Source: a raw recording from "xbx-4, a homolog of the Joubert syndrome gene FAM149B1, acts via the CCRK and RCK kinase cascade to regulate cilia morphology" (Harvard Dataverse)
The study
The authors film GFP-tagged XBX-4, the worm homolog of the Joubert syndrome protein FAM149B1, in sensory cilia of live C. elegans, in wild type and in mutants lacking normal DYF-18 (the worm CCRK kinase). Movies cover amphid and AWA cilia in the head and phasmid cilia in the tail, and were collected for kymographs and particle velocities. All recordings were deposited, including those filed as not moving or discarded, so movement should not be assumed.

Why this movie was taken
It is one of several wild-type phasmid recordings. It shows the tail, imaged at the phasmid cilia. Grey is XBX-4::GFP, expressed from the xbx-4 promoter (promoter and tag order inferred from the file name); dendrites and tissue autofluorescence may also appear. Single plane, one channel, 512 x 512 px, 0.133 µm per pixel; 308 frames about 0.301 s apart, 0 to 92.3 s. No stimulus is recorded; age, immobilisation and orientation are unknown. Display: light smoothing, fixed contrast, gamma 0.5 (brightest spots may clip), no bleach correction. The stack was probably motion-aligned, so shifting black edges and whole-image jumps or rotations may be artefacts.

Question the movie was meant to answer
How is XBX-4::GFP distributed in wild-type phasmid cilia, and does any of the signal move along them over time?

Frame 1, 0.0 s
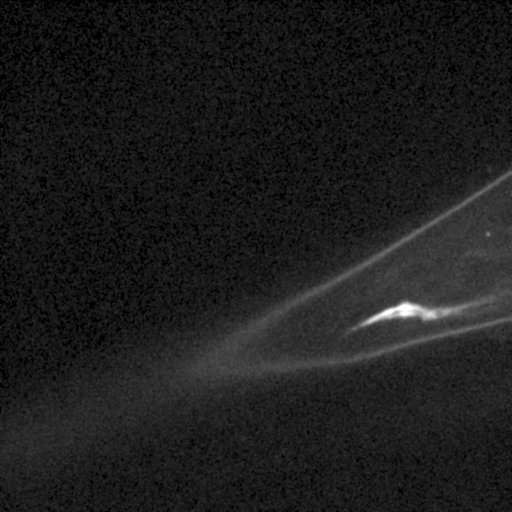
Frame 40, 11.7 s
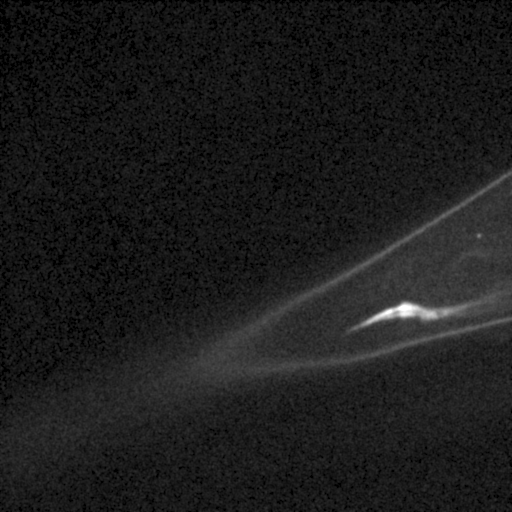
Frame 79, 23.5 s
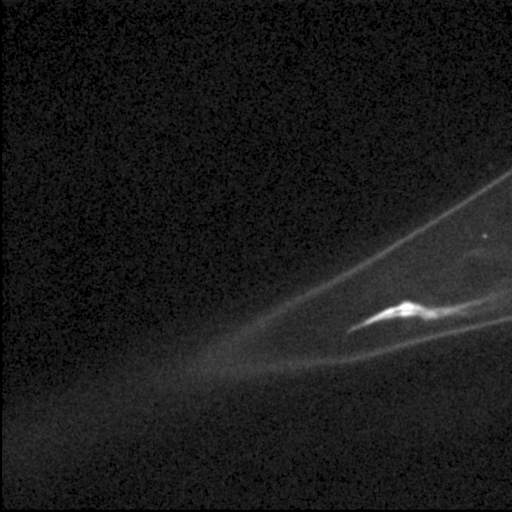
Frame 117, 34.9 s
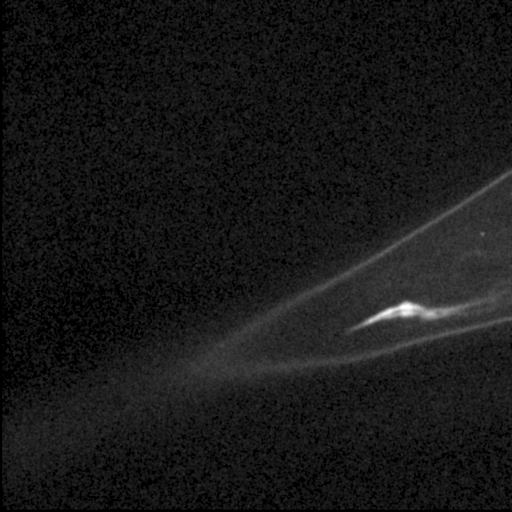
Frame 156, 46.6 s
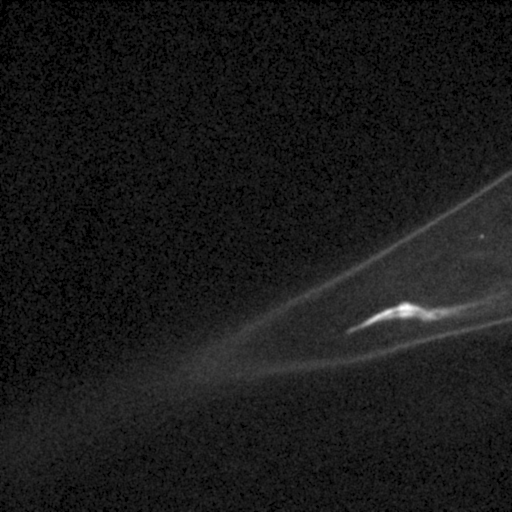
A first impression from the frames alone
XBX-4 trains move tipward and run faster in the distal half of the shaft than in the proximal half. The time-resolved measurements in the notes show XBX-4 bands moving outward at about 0.7 µm/s near the base and about 1.0 µm/s further out. The dendrite and cuticle show no such stream. In other work IFT runs at about 0.75 to 0.8 µm/s in the middle segment and about 1.2 µm/s in the distal segment (PMC3112216). I infer that XBX-4 probably stays on trains as kinesin-II is exchanged for OSM-3. If so, a regulator of the DYF-18/CCRK pathway would be carried through the motor handover zone, where this kinase pathway could act on motors or microtubules. The speed ranges nearly touch and two cilia overlap, so the acceleration is less secure than the transport itself.

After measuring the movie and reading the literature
XBX-4 bands speed up just beyond cilium base
In four of five tail-cilium tracks from four recordings of normal worms, fluorescent XBX-4 moved toward the tip slowly near the base and, by best estimate, about twice as fast a micrometre or two further out, as known ciliary transport trains do; the fifth track did not show it.

Phasmid cilia are built and kept by intraflagellar transport (IFT). Two motors share the outbound trip: slow kinesin-II takes trains through the transition zone and hands over to faster OSM-3. Does XBX-4::GFP move out and speed up on the way? The tests that would settle the carrier and the cause, an IFT marker and motor mutants, are not in this dataset.

In the main movie, shaft brightness fluctuations travel tipward and not back, while dendrite and cuticle show no such stream. The average speed is about 0.50 um/s centred 1.5 um from the base blob, 0.88 at 2.5 um, and about 1.1 beyond 3 um. Two speeds beat one in 6 of 7 held-out time blocks and, with other settings, in 7 of 8. Constant-speed synthetic trains in the same noise do not produce this, and it is present without my realignment. So averaging and alignment are unlikely sources; projection through tilt is unlikely but untested. The first reader was right about acceleration, but it is early and gradual, and the thin distal end could not be measured.

Across wild-type strands, 4 of 5 accelerate by best estimate: the main strand and wt_201 clearly (9 of 10 blocks), wt_227 with an interval that includes no change, and the lower strand of wt_203 modestly (0.4 to 0.7 um/s). The upper strand of wt_203 does not (1 of 5 blocks). wt_201 and wt_227 look like one animal. Single-train fits lean the same way but are not significant in any recording, and lag curves are partly noisy. The claim is therefore about the average stream, not individual trains.

In dyf-18_187 bright trains crawl at about 0.2 um/s without acceleration; dyf-18_181 gave no usable stream. One mutant movie supports no general statement about dyf-18.

The likeliest explanation, inferred, is that XBX-4 rides IFT trains that accelerate as OSM-3 replaces kinesin-II. IFT components in these same cilia show this profile (PMC11043347), and other IFT cargoes go from about 0.77 to 1.2 um/s between segments (PMC3112216). Transition-zone drag, overlapping cilia and mixed populations remain possible in part.

The authors quantified XBX-4 velocities, according to the record; the paper itself could not be read, so whether it reports position-dependent speed is unknown. What may be new is only the XBX-4 case of a known profile, which is what a passenger on IFT trains should show. A role at the handover is speculation.

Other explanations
(1) Slow passage through the transition zone rather than motor exchange. For: the slowest window (0.7-2.3 um) overlaps the published zone (ends ~1 um). Against: speed still rises at 1.7-3.3 um. Probably contributes; as sole cause about 0.2. (2) Out-of-plane tilt. A fall from 1.1 to 0.5 needs about 63 degrees of tilt (inference) in a segment that stays in focus, and the pattern recurs in another recording geometry. About 0.05. (3) Overlapping cilia with different speeds. Against: offset rows give the same profile and the separated lower strand of wt_203 rises from 0.4 to 0.7. For: the separated upper strand of wt_203 does not rise. About 0.1. (4) Different particle populations dominating each zone. Single-train fits are not significant (p 0.14-0.41) and lag curves are partly noisy, so not excluded. About 0.12. (5) Jitter, flicker or saturation. Realignment cannot create it, since the stack as deposited gives the same speeds; cuticle and dendrite show no stream. Jitter does add a two-way signal near the base if not regressed out. About 0.02.

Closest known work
Nearest: PMC11043347 (opened): single-molecule imaging in phasmid cilia; kinesin-II speed rises from ~0.1 to 0.35 um/s across the transition zone, then increases beyond ~1 um; trains accelerate as OSM-3 replaces kinesin-II. Same: cilium type, place and shape of the profile. Differs: motors, dynein and tubulin, not XBX-4. Left as new: only that XBX-4::GFP shows such a profile, unless the unread source paper reports it. PMC3112216 (opened): IFT-dynein light chains move at 0.75-0.79 um/s in the middle and 1.19-1.25 um/s in the distal segment; other proteins, two-segment averages. PMC9391949 (opened): XBX-4 regulates DYF-18; no XBX-4 transport data in the passages read. PMC13126320 (opened): xbx-4 behaviour; no transport data in the passages read. PMC10281263 (opened): interview citing the source paper. PMC12237634 (opened): no mention of FAM149B1 or XBX-4. PMC3555974 and PMC3555962 (abstracts only): kinesin coordination in amphid cilia.

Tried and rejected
A first pass on the other movies that included the saturated base was dominated by zero-lag flicker (apparent 2.5 um/s both ways); redone on the shaft only. Subtracting only the frame mean let jitter give equal forward and retrograde scores near the base, so axial-shift and linear terms were regressed out. Late, unsaturated frames of the base gave no stream (0.03-0.05). Single-train fitting was not significant in any wild-type recording: main p 0.14-0.41; wt_201 9/12 faster distally, p 0.18; wt_227 6/10, p 0.49; wt_203 lower 5/8, p 0.74; the time-reversed main movie gave 2/5 and the column-shuffled one none. Retrograde trains were not resolved. wt_203 jumps at about frames 48-66, so only later frames were used.

